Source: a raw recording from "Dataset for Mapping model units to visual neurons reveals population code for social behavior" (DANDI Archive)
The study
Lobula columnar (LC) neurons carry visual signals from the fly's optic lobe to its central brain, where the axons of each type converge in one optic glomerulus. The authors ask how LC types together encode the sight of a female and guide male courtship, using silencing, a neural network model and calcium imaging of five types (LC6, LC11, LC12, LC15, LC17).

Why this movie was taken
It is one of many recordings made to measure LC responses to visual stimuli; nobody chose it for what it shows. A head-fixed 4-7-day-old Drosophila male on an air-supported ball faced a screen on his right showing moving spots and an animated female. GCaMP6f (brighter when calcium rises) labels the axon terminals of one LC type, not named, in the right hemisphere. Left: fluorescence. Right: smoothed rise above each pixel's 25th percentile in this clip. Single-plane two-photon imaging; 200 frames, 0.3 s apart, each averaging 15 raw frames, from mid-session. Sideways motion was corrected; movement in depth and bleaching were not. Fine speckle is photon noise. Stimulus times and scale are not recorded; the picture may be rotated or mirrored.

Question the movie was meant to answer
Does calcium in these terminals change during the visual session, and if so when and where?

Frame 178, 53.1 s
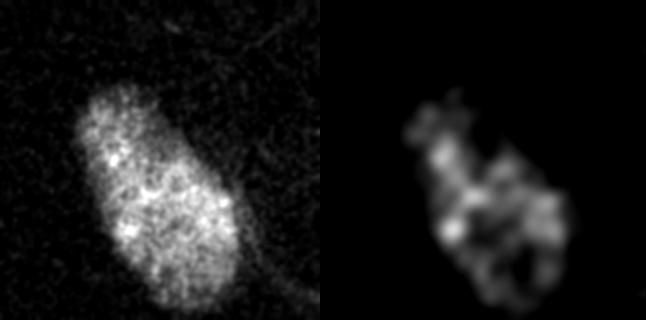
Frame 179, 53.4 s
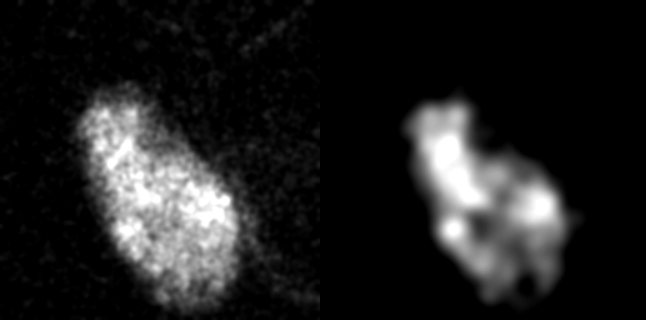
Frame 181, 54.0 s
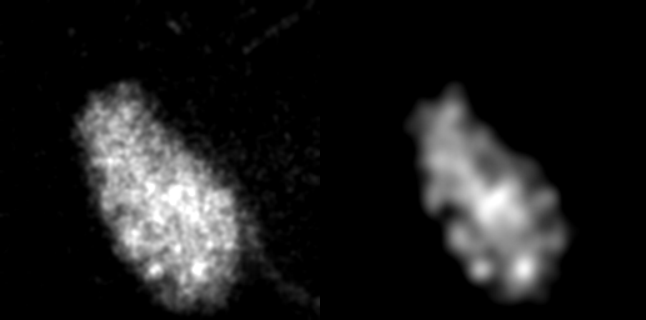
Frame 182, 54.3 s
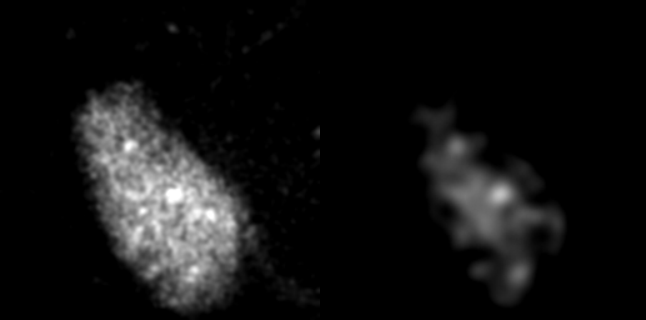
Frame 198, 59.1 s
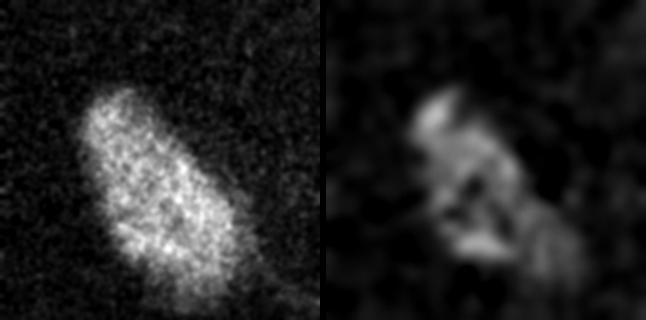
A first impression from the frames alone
The largest calcium burst coincides with a field-wide drop in background, a possible built-in trace of the visual stimulus. Seen: the surround darkens from 52.8 s, is lowest around 53.4-54.3 s and recovers by about 54.6 s, while the terminals give by far their largest response. A smaller dimming accompanies the weak 7.5-8.4 s response. The strong bursts at 27.0-29.4 s and 59.1-59.7 s have no comparable dimming, so bright terminals do not simply pull the detector baseline down. Established: stray screen light can enter two-photon detectors (PMC7899518). Inference: a large dark object filled part of the screen and drove many LC cells. If so, the tissue-free pixels record screen brightness, stimulus-linked bursts could be identified without the log, and bursts without dimming would reflect smaller objects or non-visual input.

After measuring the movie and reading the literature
Screen light probably leaks into the calcium images
In five of six recordings the area around the fly's visual nerve endings dims for one to two seconds at a time, most likely because the microscope picks up a little light from the stimulus screen, which goes dark when a large black disc is shown.

The cause could not be tested directly: there is no stimulus log and no screen-off recording here. What follows separates what is seen from what is inferred.

Seen: the largest calcium burst of this movie does coincide with a dimming of the whole surround. Tissue-free pixels fall from about 5 units to the display floor over frames 177-182 and recover by frame 184, while the glomerulus climbs from 117 to 171. A smaller dip accompanies frames 26-29. Across six movies I count nine multi-frame dips in five; six are deep and last about 2 s. The link with large bursts is partial: the movie's largest burst falls in a dip in three of six movies, and 32 of 38 bursts fall outside dips.

The lost signal behaves like light. Clip-corrected background variance rises with its mean in all six movies, which clipping alone does not produce, although the slope is above that of fluorescence, most in 766. In the 781 step dip, tissue spanning a fourfold range of brightness loses about 9-11 units, less in the brightest bin, as an additive pedestal would and a laser drop would not. Adding the loss back removes an artificial notch at frame 182 and raises the main peak from 176 to 193, so uncorrected traces understate such responses and can show false dips.

Inferred: the light is from the projector and the deep dips are large black discs. Their shapes, a step with a flat bottom (2 of 9), a one-second ramp with plateau (1) and a ramp with abrupt reset (3), resemble the paper's looms, which reach full size almost at once, and its spots enlarging at 10-80 deg/s. I put screen light at about 90% and disc stimuli at about 80%. Against this, models could not assign speeds to most dips, and small background fluctuations did not repeat every 10 s as the animated female does; those may come from the moving fly.

One part of the first reader's inference must be narrowed. Bursts without dimming fit 20-degree moving spots, which should change screen light little; they are not evidence of non-visual input.

Biologically this is ordinary: LC6, for one, is known to respond to dark looming and darkening. Technically, stray stimulus light is a known nuisance (PMC7899518, PMC7515906). The passages read in the source do not mention it. What is left is practical: these public recordings may carry timestamps of large dark stimuli, and background should be corrected before small decreases are read as inhibition.

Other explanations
1. Detector baseline pulled down by bright fluorescence. FOR: the deepest main dip has the largest burst. AGAINST: 32 of 38 bursts occur outside dips; the 781 step dip has a falling glomerulus. About 1%.
2. Laser power drop or shutter. FOR: field-wide; autofluorescence would also carry photon noise. AGAINST: terminals rise during several dips; in 781 the loss is not proportional to brightness. About 2%.
3. Electronic offset. AGAINST: an offset would leave variance unchanged; variance falls with the mean and clipping does not explain it. About 1%.
4. Z-motion or registration. AGAINST: loss also in tissue-free areas; outline unchanged in frames viewed. Under 1%.
5. The fly or another object blocking or reflecting ambient or screen light. FOR: also additive photons; could explain the small irregular fluctuations. AGAINST: six dips of about 2 s with step or ramp-reset shapes in five flies. About 6% for the deep dips; open for the small fluctuations.
6. Screen light, but another stimulus than black discs (full-field dimming, animated female). FOR: LC6 responds to darkening alone (PMC7744102). AGAINST: the Methods list grey blanks, spots and females only; female sequences last 10 s. About 10%, mainly for the shallow dips.

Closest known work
Nearest, PMC7899518 (opened at passages): stimulus and stray light, including computer screens, add a false background in multiphoton imaging and can be subtracted by gating. Same: additive stray light. Differs: a method tested with artificial light, not LC recordings or stimulus recovery.
PMC7515906 (opened at passages): a fly two-photon rig with matched filters, stating that stimulus light inside the detection range makes an image artefact. Same mechanism; differs in that they prevent it.
PMC9041195 (abstract only): time-interleaved LEDs to avoid this crosstalk.
PMC7744102 (opened at passages): LC6 responds to dark looming and to darkening. Same kind of neural response; no leak trace found in the passages read.
PMC5293491 (abstract only): several LC types respond to looming.
Left as new: only that this leak is present in these public recordings and might mark when large dark stimuli were shown.

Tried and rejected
Disc-area models with speeds 10-80 deg/s and a step loom: the step won clearly for the two square dips (RSS 9.9 against at least 101 in 781; 3.8 against at least 105 in 766, where most in-dip frames were excluded as fully clipped), and 80 deg/s fitted the shallow dips of 773 and 777 best, but amplitude was free and main, deep 773 and deep 777 did not separate speeds; the 781 ramp-plateau dip fitted no model well.
10-s repeats of the animated female in the background: no better than control lags in five movies and only equal to their maximum in 773; negative, without a positive control.
Uncorrected high-pass variance slopes: withdrawn, because clipping alone gives about 1.0-2.1.
Loss against tissue brightness in main, 766 and the second 781 dip: uneven, confounded by simultaneous calcium change; only the 781 step dip is used, and its brightest bin is lower (6.8).
Free-variance clipped-Gaussian estimates were unstable when most pixels clip.
Could processing make it? A 15-frame average, 1.8 px smoothing, constant background subtraction and rigid shifts cannot create a field-wide 2-s drop of this size. The fixed display floor does make the surround look blacker and hides the true depth. The clip covers 60 s of a much longer session, so counts are not rates.

